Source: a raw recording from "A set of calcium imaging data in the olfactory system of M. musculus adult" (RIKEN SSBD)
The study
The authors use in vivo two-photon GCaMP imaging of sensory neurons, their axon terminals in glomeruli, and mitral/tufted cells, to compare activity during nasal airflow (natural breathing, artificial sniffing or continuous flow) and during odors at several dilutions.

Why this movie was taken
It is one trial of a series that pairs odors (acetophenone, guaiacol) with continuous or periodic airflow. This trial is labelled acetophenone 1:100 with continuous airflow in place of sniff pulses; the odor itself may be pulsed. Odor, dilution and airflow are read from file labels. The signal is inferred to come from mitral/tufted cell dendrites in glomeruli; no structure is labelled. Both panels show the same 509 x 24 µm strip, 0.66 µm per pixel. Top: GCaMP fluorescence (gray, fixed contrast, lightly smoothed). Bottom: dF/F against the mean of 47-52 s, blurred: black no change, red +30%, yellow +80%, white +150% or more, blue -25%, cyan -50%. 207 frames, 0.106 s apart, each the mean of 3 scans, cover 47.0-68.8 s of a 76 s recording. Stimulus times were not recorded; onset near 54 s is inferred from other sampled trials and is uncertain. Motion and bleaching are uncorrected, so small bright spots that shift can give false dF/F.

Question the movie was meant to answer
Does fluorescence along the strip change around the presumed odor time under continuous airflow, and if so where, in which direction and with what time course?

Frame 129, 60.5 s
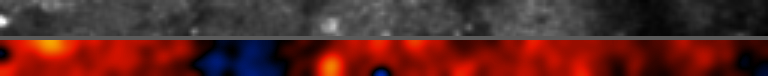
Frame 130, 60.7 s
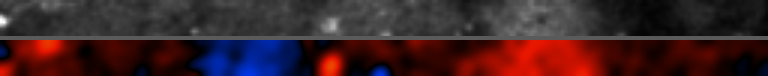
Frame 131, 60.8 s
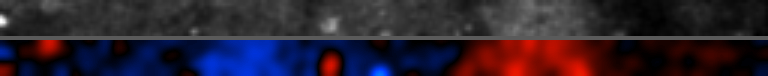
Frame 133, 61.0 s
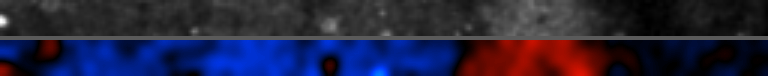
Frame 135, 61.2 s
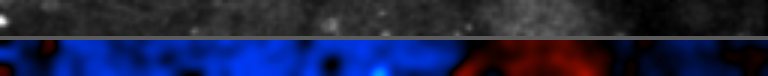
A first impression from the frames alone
Excitation peaks only after the wave train stops and outlasts the other domains by about 2.5 s. Seen: with the eleventh wave missing, this domain reaches its maximum (about 26% at 60.7 s). It stays about 10-17% up, with brief sags, until 63.2 s, while the other domains are at or below rest, and is near rest by 63.4 s. The responding tufts cleared most of their calcium in about 0.4 s, so slow clearance alone is unlikely. Inference: a sustained offset response, slow sensory input (for example low-affinity or late odor), or disinhibition while neighbours are quiet. The plateau's end broadly coincides with the lifting of suppression nearby, which fits a disinhibition account, but one trial cannot establish the link.

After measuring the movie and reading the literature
Suppressed glomerulus rebounds for seconds after odor pulses
In all six trials opened, probably from one mouse, a spot in the smell centre that dips with each odor pulse becomes brighter than rest for about two to three seconds once the pulses stop, while much of the strongly excited tissue beside it falls below rest; the cause was not tested.

Needed but not runnable: blank pulses, sensory-terminal imaging, altered train length. The one mechanism test possible, plateau end against neighbour recovery, came out against the first reader's disinhibition idea.

Odor pulses suppress one presumed glomerulus, about 70 µm wide, while tissue around it is strongly excited. After the last pulse it becomes brighter than rest for 2-3 s. In trial 114 it peaks at 60.65 s, averages +0.21 over 61-63 s with 19 of 19 frames above rest, and nears rest by 63.5 s; neighbours are about 0.2 below rest. The rise fills the domain without measurable lateral shift. Clearance is too fast to leave the tail: the domain loses 0.4 dF/F in 0.2 s between pulses.

In six of six trials, with two odors and two airflow modes, the 61-63 s mean (+0.11 to +0.29) exceeds every same-length window before odor and after 64 s. Trial 118 is weak and barely decays by 64 s. All six are apparently one field, so no claim extends to other glomeruli or animals.

The peak needs rereading. In all six trials the domain anticorrelates with its excited neighbour during the train (r -0.63 to -0.88). The last peak is the next scheduled upswing, no longer cut short by a pulse; it is the trial maximum in five of six. Troughs become shallower pulse by pulse in six of six, and in the four continuous trials the domain's mean is already above rest in the last two thirds of the train, so a slow drive, or fading suppression, precedes the offset. Deeper initial dips go with larger plateaus (rho -0.94, n = 6), but that was found after the fact and a shared gain could mimic it.

Best account, inferred: an OFF or rebound response in an odor-suppressed glomerulus, with slow hidden excitation as close rival or partner. Its site, bulb circuit or sensory neurons, is untested. Quiet neighbours do not set its end: end times do not co-vary significantly, and in both periodic trials one neighbour is strongly re-excited while the plateau continues. One neighbour stays low, so a selective link survives.

Could processing create it? Averaging three scans and light smoothing blur only about 0.1 s and a few µm. The dF/F baseline and unsubtracted offset change amplitude, not the plateau's excess over both earlier and later windows. Gamma and black level make absolute size unreliable. The excerpt hides what follows 68.8 s.

Nearest paper opened is PMC3578271: OFF and rebound responses in single juxtaglomerular cells. Left as new is the whole-glomerulus antiphase, ramp and after-response. The source paper, whose Fig. 8/S8 may plot it, was unreadable.

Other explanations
1. Slow, low-affinity or lingering odor excitation beneath pulse-locked inhibition (about 35%; may coexist with rebound). For: troughs ramp in 6 of 6, and D's mean is above rest late in the train. Against: the plateau is present with both odors at different dilutions, and D starts suppressed. Not separable from fading suppression.
2. Odor-inhibited sensory input with rebound in sensory neurons (about 25%; a location for the OFF response, so it overlaps the main explanation). For: the abstract of PMC8059884 says suppressed M/T calcium nearly always accompanies suppressed glutamate input. No test here; terminals not imaged.
3. Disinhibition by quiet neighbours as sole cause (about 10%). For: opposite sign, similar duration; within-trial smoothed D against C r -0.85 to -0.95 in the trials printed, though two decaying transients correlate anyway. Against: ends do not co-vary and C recovers early in 2 of 2 periodic trials.
4. Airflow or valve transient at odor end (about 10%). Not testable without blanks. The plateau persists when sniff pulses continue (2 of 2).
5. Slow indicator clearance alone (<2%): checks.
6. Motion, focus, bleaching, stray light (<3%): in 5 of 6 trials shift is 0.3 px or less; 113 has a tissue shift (registration gives about 10 rows, imprecise in a 36-row strip), but its plateau still exceeds later well-aligned frames by 19%. Out-of-plane motion common to all trials is not fully excluded, but neighbours move the other way and the change starts within a frame or two of the last pulse.
7. Processing of the raw data: see the full report.

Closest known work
Nearest, PMC3578271 (opened, passages read): mouse juxtaglomerular neurons with OFF calcium responses that follow odor offset at different stimulus durations, and odor-inhibited cells of which 4/7 rebound above prestimulus firing after odor. Same: inhibition then overshoot at offset in the glomerular layer. Differs: single juxtaglomerular cells and odor steps. Left as new: a whole presumed M/T glomerulus, in antiphase to neighbours under 0.6 s pulses, with a ramp and a 2-3 s after-response; one field only.
PMC8059884 (opened, passages): diverse, facilitating and suppressive glutamate input to M/T cells; prolonged increases returning slowly to baseline after offset. Differs: the passages read show no overshoot after suppression.
PMC6397952 (opened, passages): M/T cells that respond to concentration increments or decrements, ON/OFF-like. Differs: concentration steps, not rebound after a pulse train.
PMC8127944 (opened, passages): counts 1 s after the plume because inhibition can cause excitatory rebound in tufted cells (citing Cavarretta 2018). Differs: assumed, not measured in the passages read.
PMC11908152 (opened, passages): M/T glomeruli suppressed more as others are excited more. No offset plateau in passages read.
PMC6597857 (opened, passages): suppressive responses in M/T cells and a few OSN glomeruli under artificial inhalation.
PMC3610170 (opened, passages): warns that apparent offset responses can come from sniff bursts in awake mice.

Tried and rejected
Judged very unlikely: slow calcium clearance alone, stray light from neighbours, lateral motion. Not supported: trial-by-trial link between plateau end and neighbour recovery. Measurements against my reading: 118 is weak and does not decay by 63-64 s; "maximum after the train" fails in 118; under continuous airflow D's mean is above rest in the last two thirds of the train; C averages only -0.07 and -0.03 at 61-63 s in 115 and 116, so "neighbours undershoot" holds for A and B but hardly for C there. Under periodic airflow D is sniff-modulated at rest, lagging C by about 275 deg, so the 60.7 s peak mixes sniff drive with the after-response. First statistics script stopped because B never recovered in 113; redone in a check. Exponential fits of D's decay (tau 2.1-3.6 s where printed) are poorly constrained, so half-fall times are used (62.45-63.6 s). z values use overlapping windows and are descriptive only. No sensory-terminal or blank-odor movie was available.

